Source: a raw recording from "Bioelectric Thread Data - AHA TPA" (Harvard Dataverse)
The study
Bioelectric threads are fibrin threads seeded with human iPSC-derived cardiomyocytes, meant to carry excitation between pieces of heart tissue. This collection tests delivering them as sutures into one perfused healthy rat heart, mapped in repeated trials that are not independent samples.

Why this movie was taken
It is one trial of the left ventricle, before suturing (inferred from the log), with electrical pacing. Dyes: di-4-ANEPPS and RH237, both voltage-sensitive. Four panels show one field: raw grey left, change right; camera order is inferred. Top: long-wavelength camera, -dF/F 0-2.5%, bright = depolarised, much affected by motion. Bottom: green camera, dF/F 0-3.3%; per the log it picks up di-4-ANEPPS action potentials, so heart-wide brightening would be voltage, not calcium. Change runs black-purple-orange-pale yellow. Recorded trigger: 10 pulses, first at 0.12 s, then every 0.200 s; a stimulus does not imply a response. Electrode site and use of a contraction blocker are not recorded. 409 frames of 5 ms (averaged from 1 ms), 0-2.04 s, the whole recording; scale unknown. Change is against a running 0.4 s baseline, lightly smoothed, damped in dim areas. Motion is uncorrected: flicker at edges and texture can be movement, glow beside tissue scattered light.

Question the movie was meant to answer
Does fluorescence over the ventricle change during pacing, where, and how is any change timed relative to the stimuli?

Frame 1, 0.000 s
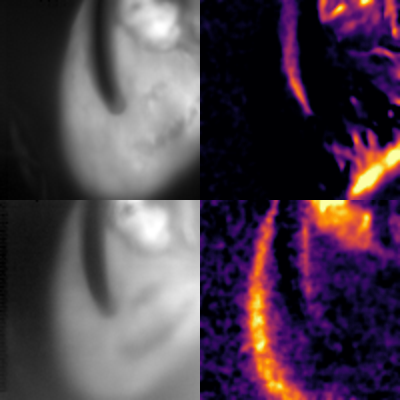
The left ventricle of a Langendorff-perfused rat heart fills the field, kept alive by solution driven through its coronaries. Its wall is a sheet of cardiomyocytes coupled by gap junctions. When one region depolarises, sodium channels fire and current passes to neighbouring cells, so an action potential normally crosses a rat ventricle in roughly ten to twenty milliseconds, repolarises over some tens of milliseconds and triggers contraction through calcium release. Two membrane dyes report that voltage. The trial asks whether pulses every 200 ms, a rate of 300 per minute, capture this healthy muscle before any thread is sutured in. The dark rod against the wall is probably the pacing electrode or a holder, and the pale lobe near the base may be atrial appendage.

The first recorded pulse is still 120 ms away, yet the heart does not look fully at rest. The lobe glows broadly in the green camera and more patchily in the other, which suggests depolarised tissue rather than a moving edge. The ventricular interior is nearly quiet, with a faint green remnant beside the lobe that could be the tail of a beat begun before the recording. Signal along the margins and the rod's edges instead fits a heart displaced slightly from its running average. One frame cannot establish the rhythm.

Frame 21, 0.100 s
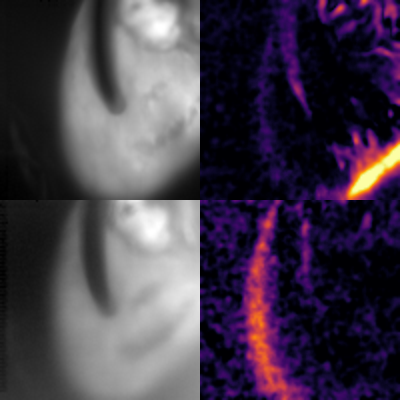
The ventricle rests while the basal lobe completes a brief activation. The lobe's glow falls from strong to faint within 10 ms and is gone by about 15 ms in both cameras, as repolarisation of a short atrial action potential would look, and the faint green remnant in the ventricular wall fades over the same 20 ms. Together they suggest that the recording opens on the end of a heartbeat, perhaps a paced one, rather than on undisturbed rest. No ventricular beat follows the lobe's event, whereas in unpaced trials of this heart the ventricle fires 45 to 55 ms after the atrial tissue. The AV node was therefore probably refractory.

The ventricle also makes a small movement. By 35 to 50 ms a band appears along the free wall and around the apex in the long-wavelength camera, while the green signal on the same margin weakens; by 85 ms the long-wavelength band has nearly gone and the green one has partly recovered. Those opposite changes are what a margin drawn slightly inward and then released would give. Residual contraction or pulsatile perfusion could cause it. The interior never brightens broadly, so the wall is at rest 20 ms before the first recorded pulse.

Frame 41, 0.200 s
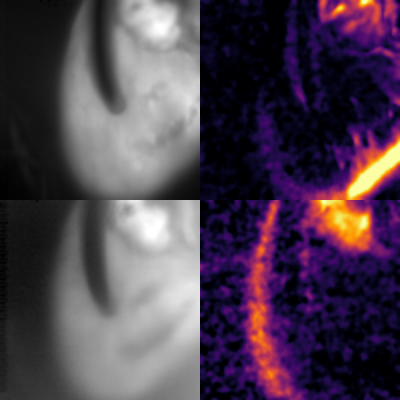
The ventricle fires an action potential just after the first pulse. At 0.115 s its wall is still quiet; by 0.125 s, 5 ms after the stimulus, muscle beside the rod and around its tip is strongly depolarised while the rest is at rest, and by 0.135 s almost the whole visible wall has followed, sparing the rod and basal lobe. That focal start makes the rod very probably the pacing electrode and favours capture over a coincidental spontaneous beat. Both cameras rise together although their raw fluorescence changes in opposite directions, which favours voltage over motion, and the outward spread fits sodium-driven conduction through gap junctions. Repolarisation is slower: the green signal fades through 0.150 s and is nearly gone by 0.185 s, a short action potential typical of rat. The long-wavelength signal falls sooner, probably because movement distorts it.

The basal lobe then fires in both cameras while the ventricle is quiet, about 80 ms after the pulse. A patch at the lobe's ventricular edge lights at 0.195 s and the whole lobe by 0.200 s. This strengthens the atrial reading, and entry from the ventricular side suggests retrograde conduction through the AV node, though an atrial rhythm of its own is not excluded.

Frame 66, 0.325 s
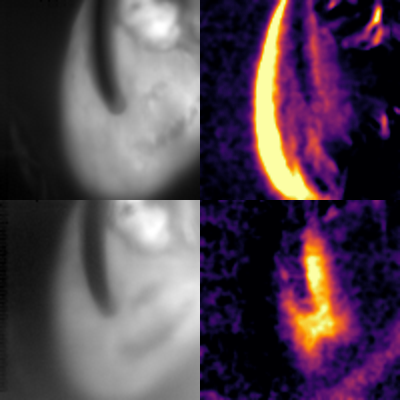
The second pulse, at 0.320 s, captures the ventricle, again from the muscle beside the rod. The wall is electrically quiet at 0.305 s; by 0.325 s, 5 ms after the stimulus, muscle around the rod's tip and along one side has depolarised while the rest remains at rest. The green signal is strong there, and the long-wavelength camera gains a weaker glow in the same region, which favours voltage over motion. Two beats starting in the same place, each within 5 ms of a pulse, leave little room for coincidence. Gap junctions should now carry the current outward; the patch's elongation could reflect faster conduction along muscle fibres or the electrode's contact line.

The basal lobe's signal has faded by 0.215 s, with no ventricular response in the following 100 ms, although in unpaced trials of this heart the ventricle answers atrial activity within 45 to 55 ms. If the paced beat had just travelled back through the AV node, that node would still be refractory. Meanwhile the opposite margins change in opposite senses as the free wall drifts slowly inward between 0.200 and 0.315 s, so part of this movement is a shift of the whole heart.

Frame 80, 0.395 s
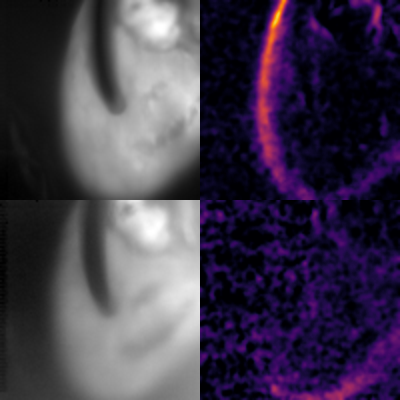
The second paced beat spreads across the visible left ventricle and then repolarises. From the patch beside the rod at 0.325 s, excitation reaches nearly the whole wall by 0.335 s, as expected for regenerative sodium current passing through gap junctions. By then the muscle at the rod tip, where the beat began, is already weaker than the more distant free wall, so early-activated cells are probably first to repolarise. The green signal drops sharply by 0.350 s, then tails away until 0.385 to 0.395 s. Rat myocytes characteristically show this shape: transient outward potassium current gives rapid early repolarisation, and a slower late phase follows. The wall is back near baseline about 125 ms before the next pulse, time for sodium channels to recover.

The long-wavelength free-wall crescent was already strong before the pulse and 5 ms after it, too early for this beat's contraction. It marks the end of the slow inward drift that began near 0.200 s, and it shrinks as this beat proceeds. The opposite margin outlasts repolarisation, also suggesting movement.

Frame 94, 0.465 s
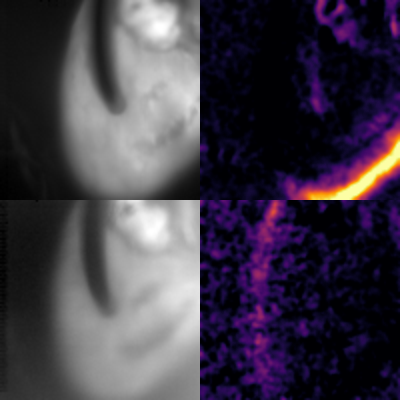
The ventricular wall stays electrically quiet between paced beats, while the heart as a whole moves. Its interior shows no broad voltage rise in either camera, so the second pulse has produced no visible extra beat.

The movement has two steps. From 0.405 to 0.430 s, the long-wavelength signal strengthens around the apex and opposite margin while the free-wall band persists, as if the edges were drawn inward. By 0.455 s the free wall has reversed, dark in the long-wavelength camera and brighter in the green, while the opposite margin stays intense. This fits the heart shifting toward its free-wall side. Rat muscle's calcium transient and force outlast its brief action potential, so this is probably late contraction and then relaxation, though perfusion or atrial pull could contribute.

The basal lobe shows only patchy, edge-like signal, with no broad two-camera rise near 0.400 s, 80 ms after the pulse. This weakens fixed one-to-one retrograde conduction as the cause of its earlier brightening.

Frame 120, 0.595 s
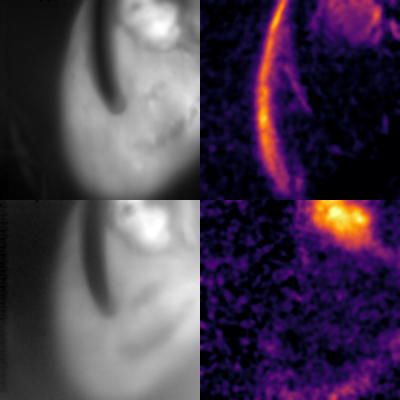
The third pulse, at 0.520 s, captures the ventricle, so all three stimuli so far have been followed by an action potential. The wall is quiet at 0.510 s, and muscle beside the rod is already lit in the frame of the pulse itself. By 0.530 s both cameras show depolarisation around the rod and across the free wall, ending at an oblique front; the basal muscle beyond it has fired by 0.535 s. Excitation therefore needs 10 to 15 ms to reach the farthest visible muscle. Repolarisation leaves only a faint green tail by 0.575 s.

The basal lobe then fires while the ventricle is nearly at rest. A patch at its ventricular edge lights at 0.590 s and the whole lobe by 0.595 s in both cameras, 75 ms after the pulse. It did so 80 ms after the first pulse but not after the second, so retrograde conduction through the AV node with intermittent block, perhaps 2:1, is possible; the pause of about 395 ms between events is just under two pacing cycles. An independent atrial rhythm remains an alternative.

The free-wall crescent, strong before the second pulse, is weak before this one and appears only afterward, by 0.580 s, so movement does not repeat identically with each stimulus.

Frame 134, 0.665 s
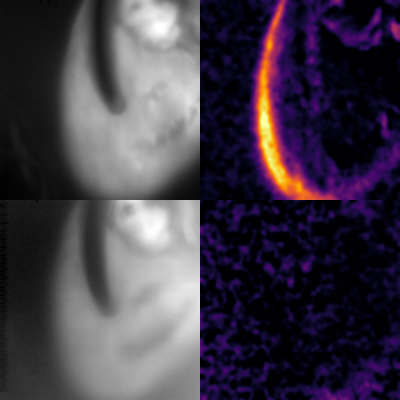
The ventricle rests between paced beats while the basal lobe finishes its own brief event. The lobe's glow collapses from strong at 0.595 s to a faint remnant in the green camera by 0.605 s, and only edge signal lasts in the long-wavelength camera. A fall this fast in both dyes fits repolarisation of a short atrial action potential, with the edges probably showing movement. The ventricular wall gives no broad voltage rise in the next 60 ms, so this activation too was not visibly conducted, as expected if the AV node is still refractory from a retrograde impulse.

The heart then moves without ventricular excitation: by 0.620 s the free-wall crescent strengthens and extends around the apex in the long-wavelength camera, easing slightly at 0.665 s. After the second pulse that margin had reversed by this stage. The crescent was already present at 0.580 s, before the lobe fired, so atrial contraction cannot have started it. The ventricle's own mechanical cycle, on top of a slower sway of the heart, is a likelier source.

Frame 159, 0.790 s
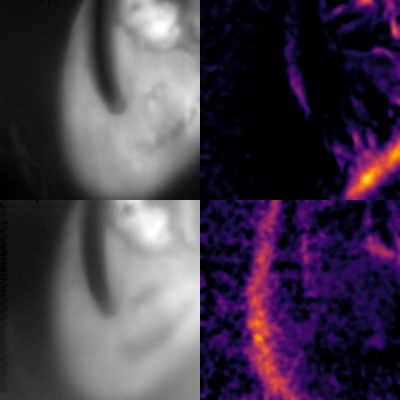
The fourth pulse, at 0.720 s, captures the ventricle, making four action potentials for four stimuli. The wall is quiet at 0.705 s. By 0.730 s muscle around the rod and along the free wall is strongly depolarised in the green camera, weaker in the long-wavelength one, and ends at the same kind of oblique basal front as the third beat. Basal muscle has joined by 0.735 s, and by 0.750 s the rod-side muscle is already well into repolarisation. This repeated pattern supports conduction outward from one pacing site.

By 0.790 s the interior has nearly recovered. The free-wall band lingers in the green camera but is dark in the long-wavelength one, so it probably reports displacement of the margin, not slow repolarisation. The long-wavelength crescent was strong before this pulse and before the second but not before the third, so its size does not follow the pacing.

At 0.790 s, 70 ms after the pulse, a small green patch has appeared at the lobe's ventricular edge, where the two earlier lobe events began. The lobe itself is still dark, so atrial tissue is probably just starting to fire.

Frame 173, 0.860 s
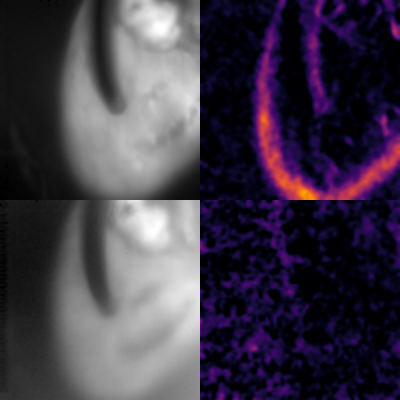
The basal lobe fires again, 75 ms after the fourth pulse, and the ventricle then stays at rest without answering. The green camera brightens across most of the lobe at 0.795 s, strongest toward its ventricular edge, and by 0.800 s the strongest signal has moved to the far side, with a patchier rise in the long-wavelength camera. By 0.815 s the green rise is gone, a brief event like the earlier ones. It now follows pulses three and four consecutively, so strict 2:1 conduction is ruled out. Three events at 75 to 80 ms, entering from the ventricular side, fit retrograde conduction with an occasional block. A sinus rhythm is less likely: in unpaced trials of this heart the cycle is about 275 to 315 ms, well above the 200 ms seen here.

The ventricular interior stays dark in both cameras, so this muscle is at rest. From 0.815 to 0.835 s the free wall's margin switches from green-bright to long-wavelength-bright and the signal wraps around the apex, easing by 0.860 s. This opposite change fits movement about 110 ms after the pulse, probably late contraction or relaxation.

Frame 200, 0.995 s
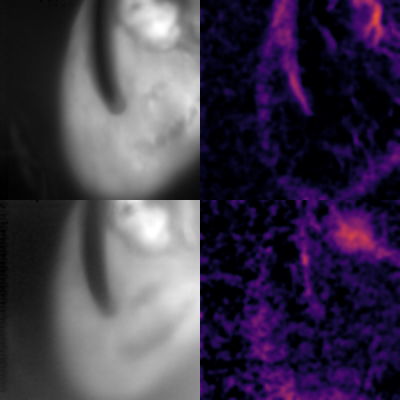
The fifth pulse, at 0.920 s, captures the ventricle, making five action potentials for five stimuli. The wall is quiet at 0.905 s. By 0.930 s the muscle beside the rod and along the free wall is depolarised in both cameras, most strongly in the green, ending at the familiar oblique basal front. Basal muscle has joined by 0.935 s, and repolarisation leaves only a faint tail by 0.995 s. A weaker strip near the apex persists throughout and matches darker tissue in the raw image, so it probably reports poor signal, not slow conduction.

The basal lobe begins to fire again, first as a patch at its ventricular edge at 0.990 s, then across much of the lobe at 0.995 s, 75 ms after the pulse. Three pulses in a row have now been followed by a lobe event, after a true pause near 0.400 s when the lobe stayed dark throughout. The glow fading at 0.000 s would fit the same series if pacing was already running before the recording began, with a pulse 80 ms earlier. Retrograde conduction with occasional block explains all of this more simply than an atrial rhythm that happens to match the pacing rate.

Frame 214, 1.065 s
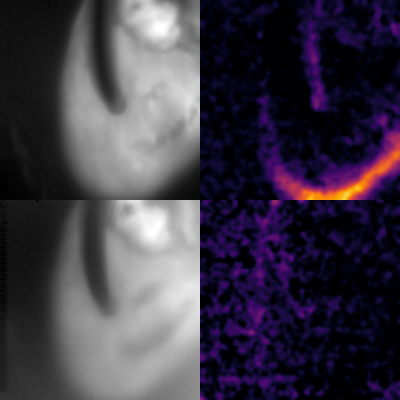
The basal lobe completes its brief activation, and the ventricle moves without firing. The lobe's depolarisation peaks at 1.000 s, is still evident in the green camera at 1.005 s, now strongest nearer the rod and the lobe's upper part, and is gone by 1.020 s. Excitation therefore crosses the lobe from its ventricular edge toward the rod side and top within a few milliseconds, as in the earlier events, which suits an impulse arriving from the AV junction. The ventricular interior stays dark in both cameras, so once more the lobe's activation is not visibly conducted and there is no extra ventricular beat.

As the lobe recovers, the ventricle's outline shifts: the long-wavelength signal climbs along the apex and both margins, peaks around 1.030 to 1.040 s, then eases first along the free wall. The green camera shows no matching rise, so this is movement rather than voltage. The rise has begun by 1.005 s, too soon for atrial contraction to have started it, and its peak 110 to 120 ms after the pulse suits the ventricle's own late contraction or relaxation. The wall is quiet 55 ms before the sixth pulse.

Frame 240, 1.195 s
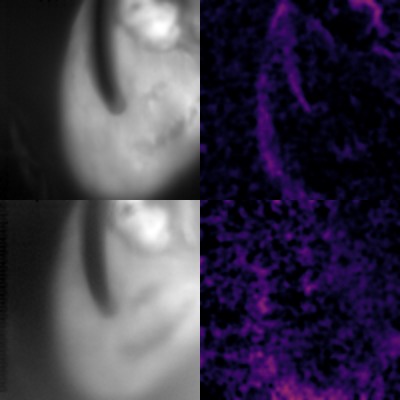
The sixth pulse, at 1.120 s, captures the ventricle, making six action potentials for six stimuli. The wall is quiet at 1.110 s. By 1.130 s muscle beside the rod and along the free wall is strongly depolarised in the green camera, more weakly in the long-wavelength one, and again stops at the oblique basal front. Basal muscle has joined by 1.135 s, and by 1.150 s the first-activated muscle has lost much of its signal. So constant a pattern suggests that sodium channels and coupling recover fully within each 200 ms cycle.

At 1.175 s the green camera still shows a faint late phase while the long-wavelength interior is dark and its apical band has vanished, probably because contraction moves the tissue.

At 1.195 s the lobe shows no broad green rise, and no patch at its ventricular edge, although each of the last three beats had lit that edge by 70 ms and the lobe by 75 ms. The retrograde impulse is therefore late or blocked, as it was after the second pulse.

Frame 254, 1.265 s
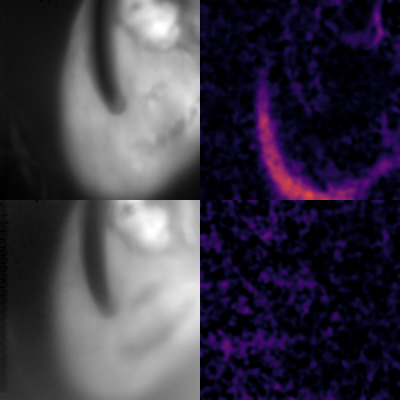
The ventricle stays electrically at rest after its sixth beat while its outline moves through a small cycle. The long-wavelength signal climbs along the free wall and around the apex from 1.205 s, peaks at about 1.220 to 1.230 s, then eases, withdrawing first from the basal end of the free wall. The green camera shows no matching rise and the rod's edge signals change too, so this is movement, not voltage. The displacement is slight, several times less than in unpaced trials of this heart, so contraction here is probably weak or partly blocked.

The basal lobe does not fire: it stays dark in both cameras throughout, and its ventricular edge never lights. The paced beat has failed to reach it, so retrograde conduction has probably blocked again, four pulses after the first missing event and after three conducted beats. That grouping resembles Wenckebach block in the AV node. The margin movement came anyway, 100 to 110 ms after the pulse, close to the previous cycle's 110 to 120 ms. It therefore needs no atrial contraction and belongs to the ventricle's own mechanical cycle, although whether it marks late contraction or relaxation is unclear. No extra beat has appeared 55 ms before the seventh pulse.

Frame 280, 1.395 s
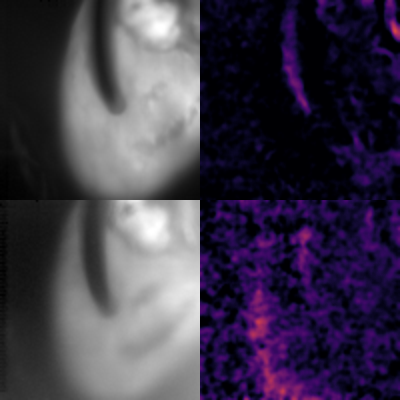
The seventh pulse, at 1.320 s, captures the ventricle, making seven action potentials for seven stimuli. The wall is quiet at 1.310 s. By 1.330 s muscle around the rod and along the free wall is depolarised, strongly in the green camera and weakly in the other, with the usual oblique basal front. Basal muscle has joined by 1.335 s, and the first-activated cells are repolarising by 1.350 s.

The basal lobe then fires in both cameras at 1.375 s, 55 ms after the pulse, and is dark by 1.395 s, with no new ventricular response. This event differs from the others in more than its timing: no patch at the ventricular edge precedes it, and the whole lobe lights almost at once. It also ends a pause of about 375 ms since 1.000 s, longer than the sinus cycle of about 275 to 315 ms in unpaced trials of this heart. It could be an escape beat from the sinus node, delayed by the preceding fast atrial rate and reaching the lobe by another route. Faster retrograde conduction after a rested AV node is the alternative.

Before the pulse, the apical margin signal rises again at 1.285 s without a lobe event, so ventricular movement or perfusion probably contributes. By 1.395 s only a green free-wall band remains, probably mostly movement.

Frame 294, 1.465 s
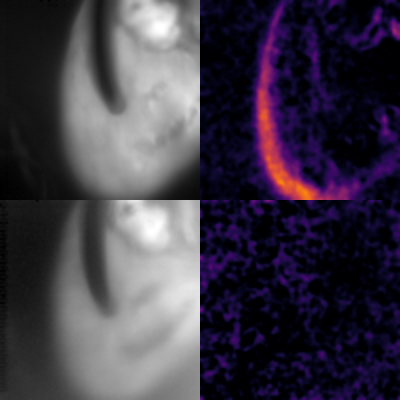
The ventricle goes through its mechanical cycle after the seventh beat while its muscle stays electrically at rest. The green free-wall band fades by 1.420 s as the long-wavelength signal takes over the same margin. This opposite change, with matching shifts at the rod's edges, supports contraction giving way to relaxation rather than slow repolarisation.

The movement starts along the apex and the margin opposite the free wall at 1.405 s, then reaches the free wall. It peaks around 1.440 to 1.455 s and eases first on that opposite margin, so the heart probably rocks or twists rather than simply swelling as it relaxes.

This peak comes 120 to 135 ms after the pulse, later than in the last two cycles, although the lobe fired earlier. That argues against atrial contraction alone setting the timing; perfusion could contribute. The wall has not answered the lobe's event 90 ms on, perhaps because the paced beat left the AV node refractory, and no extra beat has appeared 55 ms before the eighth pulse.

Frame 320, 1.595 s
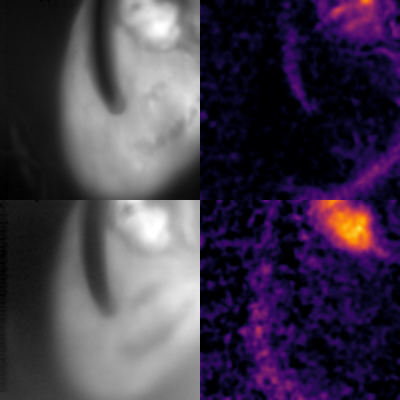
The eighth pulse, at 1.520 s, captures the ventricle, making eight action potentials for eight stimuli. The wall is quiet at 1.510 s. By 1.530 s muscle beside the rod and along the free wall is strongly depolarised in the green camera and weakly in the other, up to the same oblique basal front. Basal muscle has joined by 1.535 s, and by 1.550 s the first-activated cells have already lost much of their signal. By 1.575 s a faint late phase remains, and the long-wavelength crescent has vanished, as expected if contraction displaces the margin.

The basal lobe, dark in the green camera at 1.575 s, fires in its usual way: a faint patch at the ventricular edge at 1.590 s, then the lobe in both cameras at 1.595 s, 75 ms after the pulse. Return to the old delay and the old direction of entry, 220 ms after an event that had neither, suggests renewed retrograde capture after one beat of different origin. An irregular atrial pacemaker would have no reason to resume both.

The crescent eased at 1.485 s and strengthened by 1.510 s with the lobe dark, so movement before a pulse does not require an atrial event.

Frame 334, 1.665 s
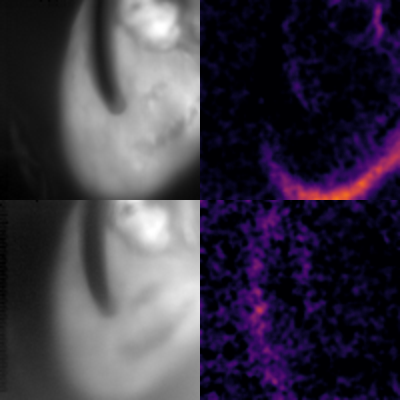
The basal lobe repolarises, and the ventricle completes its mechanical cycle without firing. The lobe's green signal is strong at 1.595 s, only a faint remnant at 1.605 s and gone by 1.620 s, again as brief as a short atrial action potential. The ventricular interior stays dark in both cameras for 70 ms after that event, so it was not visibly conducted, and no extra beat has appeared 55 ms before the ninth pulse.

The margin movement peaks at 1.620 to 1.630 s, 100 to 110 ms after the pulse, then eases first along the free wall, as after beats five and six. Beat seven, whose lobe event came early, had a later peak and the reverse order of easing. Atrial timing may therefore modify ventricular relaxation rather than drive the movement alone, though one odd cycle is thin evidence.

As the free wall's long-wavelength signal withdraws, its green band returns by 1.655 s, an opposite change that fits movement, not depolarisation.

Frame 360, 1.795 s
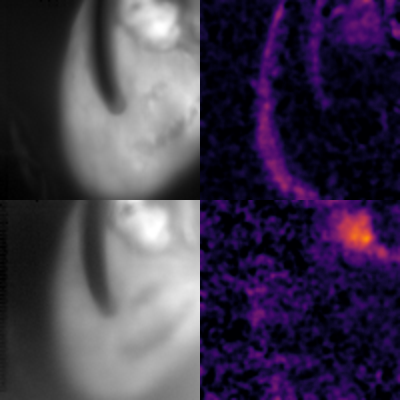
The ninth pulse, at 1.720 s, captures the ventricle, making nine action potentials for nine stimuli. The wall is quiet at 1.710 s. By 1.730 s muscle beside the rod and along the free wall is depolarised, strongly in the green camera and weakly in the other, behind the usual oblique basal front. Basal muscle has joined by 1.735 s, the first-activated cells are repolarising by 1.750 s, and only a faint late phase remains at 1.775 s.

The basal lobe, still dark in green at 1.775 s, begins to fire at its ventricular edge at 1.790 s and across the lobe in both cameras at 1.795 s, again 75 ms after the pulse. An atrial pacemaker reset by the seventh beat's early event would probably have kept that phase, so two returns to the old delay and the old direction of entry favour retrograde conduction through the AV node.

The free-wall crescent, lost during contraction, is already returning by 1.790 s, before atrial contraction could follow this lobe event. The movement therefore starts with the ventricle's own mechanics.

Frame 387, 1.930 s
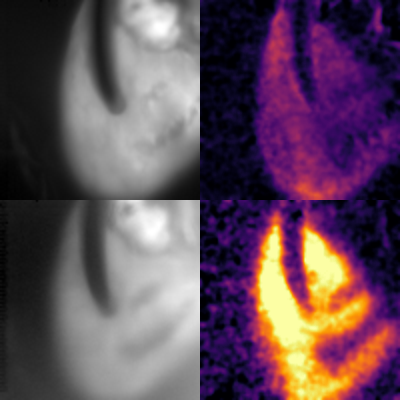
The tenth and last recorded pulse, at 1.920 s, captures the ventricle, making ten action potentials for ten stimuli. The wall is quiet at 1.910 s, and a small patch beside the rod is already lit in the frame of the pulse. By 1.930 s the muscle beside the rod, along the free wall and toward the apex is depolarised, strongly in the green camera and weakly in the other, while basal muscle beyond the oblique front has yet to fire. Two weaker strips match dark tissue in the raw green image, so they are probably vessels or poorly stained muscle rather than slow conduction.

Beforehand, the lobe's activation peaks at 1.800 s, 80 ms after the ninth pulse, and ends by 1.820 s without a ventricular response. The margin movement is strong at 1.820 to 1.840 s, eases, then strengthens again at 1.885 s with the lobe dark in green. It fades first opposite the free wall, as after beat seven, though this lobe event came at the usual delay, so a link between atrial timing and the order of easing looks weak. Lobe events were missing after pulses two and six; if retrograde block recurs every fourth beat, the lobe should stay silent after this pulse.

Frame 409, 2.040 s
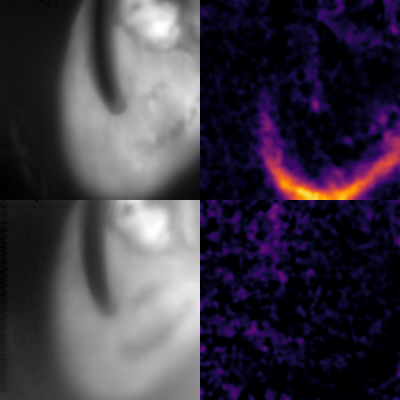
The ventricle completes its tenth paced beat and returns to electrical rest, ending the recording with ten action potentials for ten stimuli and no extra beat visible. Basal muscle has joined by 1.935 s, 15 ms after the pulse, and the first-activated cells are well into repolarisation by 1.950 s. The green signal is low by 1.985 s and near baseline by 2.020 s, consistent with a brief early outward potassium current and a slower late phase.

The basal lobe does not fire: it and its ventricular edge stay dark in every frame to 2.040 s, 120 ms after the pulse, though conducted beats reached it by 80 ms. The event is again missing at the fourth pulse of a group, as after pulses two and six. Periodic retrograde block in the AV node, resembling Wenckebach, explains this best.

Margin movement starts opposite the free wall by 2.005 s, reaches the apex by 2.020 s and is levelling off at 2.035 to 2.040 s, about 115 ms after the pulse. With green quiet and the lobe silent, this is the ventricle's own late contraction or relaxation. Electrical capture and the conduction pattern repeat faithfully, while the mechanics vary slightly from beat to beat.

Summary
Cardiomyocytes of the left ventricle work as one excitable sheet: sodium current fires each cell and gap junctions pass excitation on. The recording opens on the tail of a beat, with a basal lobe repolarising, and the wall is quiet by 0.115 s. Pulses from 0.120 to 1.920 s were then followed by ten action potentials. Each began beside the rod within about 5 ms (0.125 and 0.325 s), reached an oblique front by 10 ms and included basal muscle by 15 ms. Repolarisation was fast then slow: half complete 20-27 ms after local activation and about 80% complete by 37-58 ms. That is shorter than the 56 ms half-time reported optically in sham rat ventricles paced more slowly (PMC4997968). The outline then shifted, usually most strongly 100-130 ms after the pulse with the interior dark, from late contraction or relaxation. The basal lobe, probably atrial, also fired briefly (about 0.200, 0.595, 0.795, 1.000, 1.375, 1.595 and 1.800 s) without any ventricular response. At 2.040 s the ventricle was electrically quiet and the margin movement was levelling off.

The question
The movie answers clearly that fluorescence changes over the ventricle, and how it is timed. All ten stimuli were followed by a rise beginning beside the rod and spreading over almost the whole visible wall, with no extra beats. Frames at 0.115, 0.125 and 0.135 s show rest, onset and spread; 0.510, 0.530 and 0.535 s show the front and its completion, repeated through 1.910, 1.930 and 1.935 s. Both cameras rising despite opposite raw changes favours voltage. The answer is partial for conduction speed and exact recovery time, because of 5 ms frames, unknown scale and motion. The first 0.12 s is a poor stimulus-free control, since the heart's state at 0.000 s suggests pacing was already running. One heart gives no replication.

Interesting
1. The lobe fired 75-80 ms after most pulses, lighting first at its ventricular edge, but stayed silent after pulses two, six and ten. One event, at 55 ms after pulse seven, lacked that leading edge. Unpaced trials of this heart have a cycle of about 275-315 ms with the atrial tissue leading by 45-55 ms, so 200 ms intervals favour retrograde conduction through the AV node. Block every fourth beat resembles Wenckebach; the 55 ms event may be a sinus escape. I am fairly confident of retrograde conduction, less so of the mechanism of block. Record an atrial electrogram, vary the pacing interval and block the node.

2. Margin movement was locked to pacing throughout and persisted without lobe events, so atrial contraction is not needed. In the first second a slower sway, not locked to the pulses, was added, which explains much of the beat-to-beat difference. Movement was several times smaller than in the unpaced trials, so a contraction blocker may have been present. Confidence is moderate. Measure pressure, hold perfusion steady and record whether a blocker was used.

3. The front stayed oblique, delaying basal muscle. Fibre-aligned conduction or the electrode's contact line could explain it. The repetition is secure, the cause uncertain. Map at 1 ms from several pacing sites and compare with fibre orientation; this would provide a baseline for the suture.

